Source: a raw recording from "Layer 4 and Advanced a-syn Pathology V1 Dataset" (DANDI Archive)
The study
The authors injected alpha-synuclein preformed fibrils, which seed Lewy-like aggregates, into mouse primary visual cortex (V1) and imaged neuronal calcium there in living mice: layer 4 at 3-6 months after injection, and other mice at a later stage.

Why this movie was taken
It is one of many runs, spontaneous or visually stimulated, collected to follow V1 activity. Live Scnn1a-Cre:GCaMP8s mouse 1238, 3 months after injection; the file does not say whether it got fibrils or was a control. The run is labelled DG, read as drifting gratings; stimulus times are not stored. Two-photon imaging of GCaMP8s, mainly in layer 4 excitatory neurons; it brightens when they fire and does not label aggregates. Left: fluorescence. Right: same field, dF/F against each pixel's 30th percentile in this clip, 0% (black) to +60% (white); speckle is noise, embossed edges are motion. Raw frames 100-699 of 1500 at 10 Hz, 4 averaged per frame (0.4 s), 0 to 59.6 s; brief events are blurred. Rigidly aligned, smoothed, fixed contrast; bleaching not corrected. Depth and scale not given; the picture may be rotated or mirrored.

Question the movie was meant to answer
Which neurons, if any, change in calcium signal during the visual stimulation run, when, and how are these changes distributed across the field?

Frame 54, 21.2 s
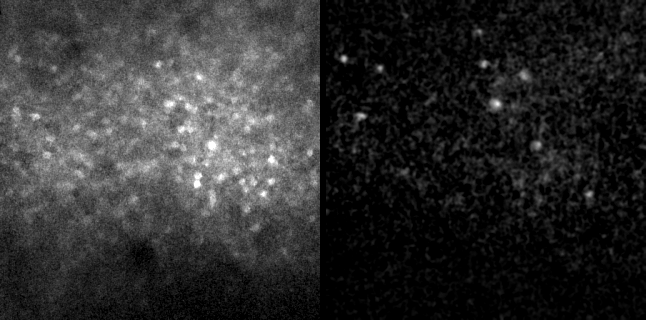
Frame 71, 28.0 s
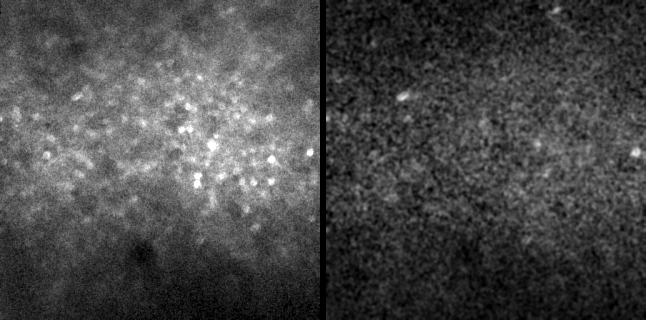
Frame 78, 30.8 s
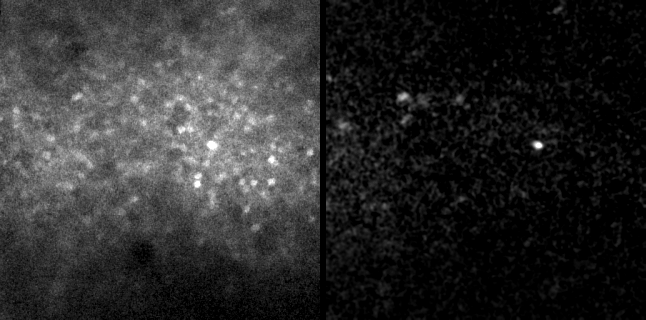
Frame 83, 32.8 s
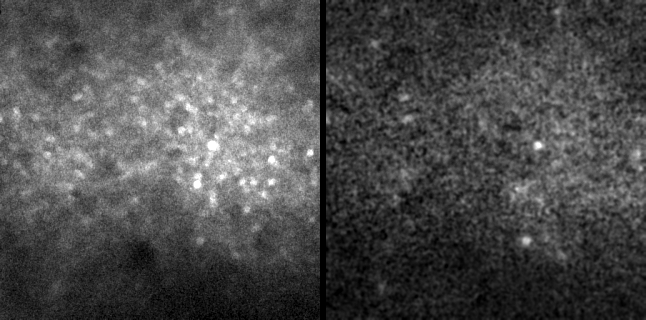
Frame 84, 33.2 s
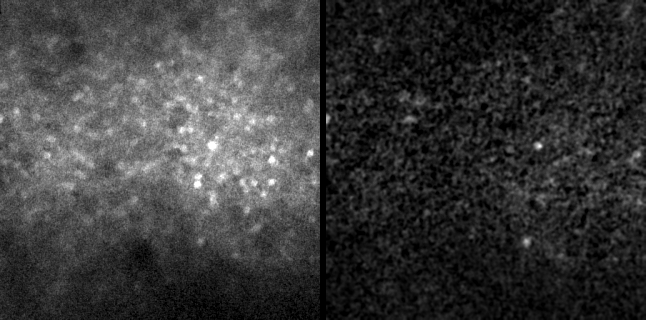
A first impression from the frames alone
One neuron flashes late in the 4 s cycle, often when the field is dark: a possible stimulus-offset cell. Seen: this soma flashes at about 18.4, 30.4, 38.8 and 50.8 s, and is faintly raised at 59.6 s. At 38.8 and 50.8 s almost everything else is at baseline. Many diffuse rises start near multiples of 4 s (16.4, 28.0, 32.4, 36.4, 48.0, 52.4 s), so the first four flashes fall about 2-3 s into the cycle. Inference: the cell may respond to grating offset, to the blank, or to release from inhibition, rather than join the shared drive. Off responses are known in V1. Four or five events are few, and stimulus times are missing.

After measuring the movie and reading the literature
One neuron flashes late; offset role is unproven
In a mouse's visual cortex, one nerve cell's seven clearest flashes all came late in a repeating 4-second cycle, but one such cell among 120 is about what chance would give, and without stimulus times it cannot be called a cell that responds when the stimulus ends.

The tests that would show an offset cell could not be run: no grating log is stored, and only 600 of 1500 raw frames are in the clip. The one strict test that could be run, correcting for the number of cells, came out against singling out this neuron. One far-phase region of 120 passes p<0.02, where chance gives about 1.3, and its Bonferroni p is 0.59.

What is seen is solid. The patch brightens together about every 4 s (cycle-shift p=5e-5). The same period appears in 2 of 3 other grating runs. It is not significant by cycle shift in the spontaneous run, though another test was marginal (p=0.045), and it is absent in mouse 1807. The modulation scales with resting fluorescence, so it is not additive screen light. A compact soma flashes at 18.8, 30.4, 38.8, 50.8 and 59.6 s as the reader said, and also at 2.8 and 6.4 s. All seven peak at 2.4-3.6 s of the cycle, while the field peaks near 1.6 s; three weaker crossings do not. The field is dark at only two of the seven.

Is the lateness real? For: 4.0 s is the cell's strongest period of 97, both halves give the same phase, q=0.023, block-shuffle p=0.018, and it lags the field by 1.28 s (0.98-1.65). Against, beyond the chance count: the second half alone is not significant (p=0.185), one cycle dominates (p=0.037 without it), and event phases fail after comparison over cells (p=0.84). The cell was not found in the other run of this mouse. Mouse 1420 has 4 of 120 late regions, 2 of 120 with weaker background subtraction, against 0.66 expected; that supports late cells as a kind, not this one.

Could processing have made it? Four-frame averaging limits timing to 0.4 s and could alias a fast rhythm; raw frames are not available to check. It would not place one compact soma late. Background subtraction moves the phase from 2.23 to 2.69 s but does not create it. The excerpt holds only 15 cycles, so chance clustering is the main danger.

Cause is untested. Four of seven rises begin at 2.0-2.4 s, as the field falls, which suits an offset or blank response; a late-phase simple cell would look alike, and in mouse 1420 late regions turn on while the field is still high. Offset-preferring cells are already common in mouse V1 (PMC9072422). Nothing ties this cell to fibrils.

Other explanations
1. Coincidence in a hand-picked active neuron, ~0.4. For: 1 of 120 is the chance expectation, Bonferroni 0.59, Rayleigh 0.84 after maximum over ROIs, second half alone p=0.185, one dominant cycle. Against: q=0.023, 4.0 s the best of 97 periods, and two events the reader did not list also fall late.
2. Late ON response (simple cell late in a slow drift, or long latency), ~0.2. For: three of seven rises do not begin at 2.0-2.4 s; in mouse 1420 late ROIs turn on 1.2-1.6 s after the field rises while it is still high. Against: 4 of 7 rises begin as the field falls.
3. Reversed labels (bulk follows grating offset, this cell the onset), ~0.06. Not testable without logs.
4. Artefact, ~0.04. Over-subtraction shifts the phase later (2.23 s at k=0 to 2.69 s at k=1) but does not create it; motion, light leak and duplicates tested against.
5. Fibril pathology: not assessable, injection status unknown.

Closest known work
Nearest: PMC9072422 (opened at passages): mouse V1 two-photon GCaMP6s; OFF cells 55% of the population, ON 27%, both 18%. Same: V1 cells preferring offset. Differs: luminance OFF mapped by receptive-field kernels, not timing after gratings. What would be left as new is only sparse late-phase cells in Scnn1a layer 4 during gratings, unproven here.

PMC2441438 (opened at passages): ferret areas 17/18; cites layer IV delayed OFF responses and measures OFF responses after brief squares. Differs: species, stimulus, population signals.

PMC4537103 (opened at passages): mouse V1 late rebound after a brief grating flash, distinguished from the OFF response; not evident in LFP for flashes over 200 ms.

PMC6971207 (opened at passages): Scnn1a layer 4 calcium imaging with gratings; no offset cells in the passages read.

PMC8643497 (opened at passages): fibril-seeded hyperactivity in somatosensory L2/3; different question.

PMC7092962 (opened for offset/OFF/gray screen, no match). PMC13585280 (opened for offset/OFF, reference-list hits only).

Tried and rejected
Stimulus repeats from cycle-to-cycle population similarity: no lag stood out. Same cell in the second 1238 DG run: field matched (r=0.50, shift 50,-12 px) but no soma or clear transient at the predicted place. Spontaneous run of 1238: field does not match. Late ROIs in the second 1238 run: 2 of 120 at k=1 (1 at BH q<0.05), 1 at k=0.7. Mouse 1807: no field clock, and its far-phase ROIs (8 of 120 at k=1 against 1.3 expected) scatter on both sides, so far phases also arise without a usable reference. The earlier claim "only late outlier of 38 locked ROIs" is withdrawn as evidence, since one is expected by chance.

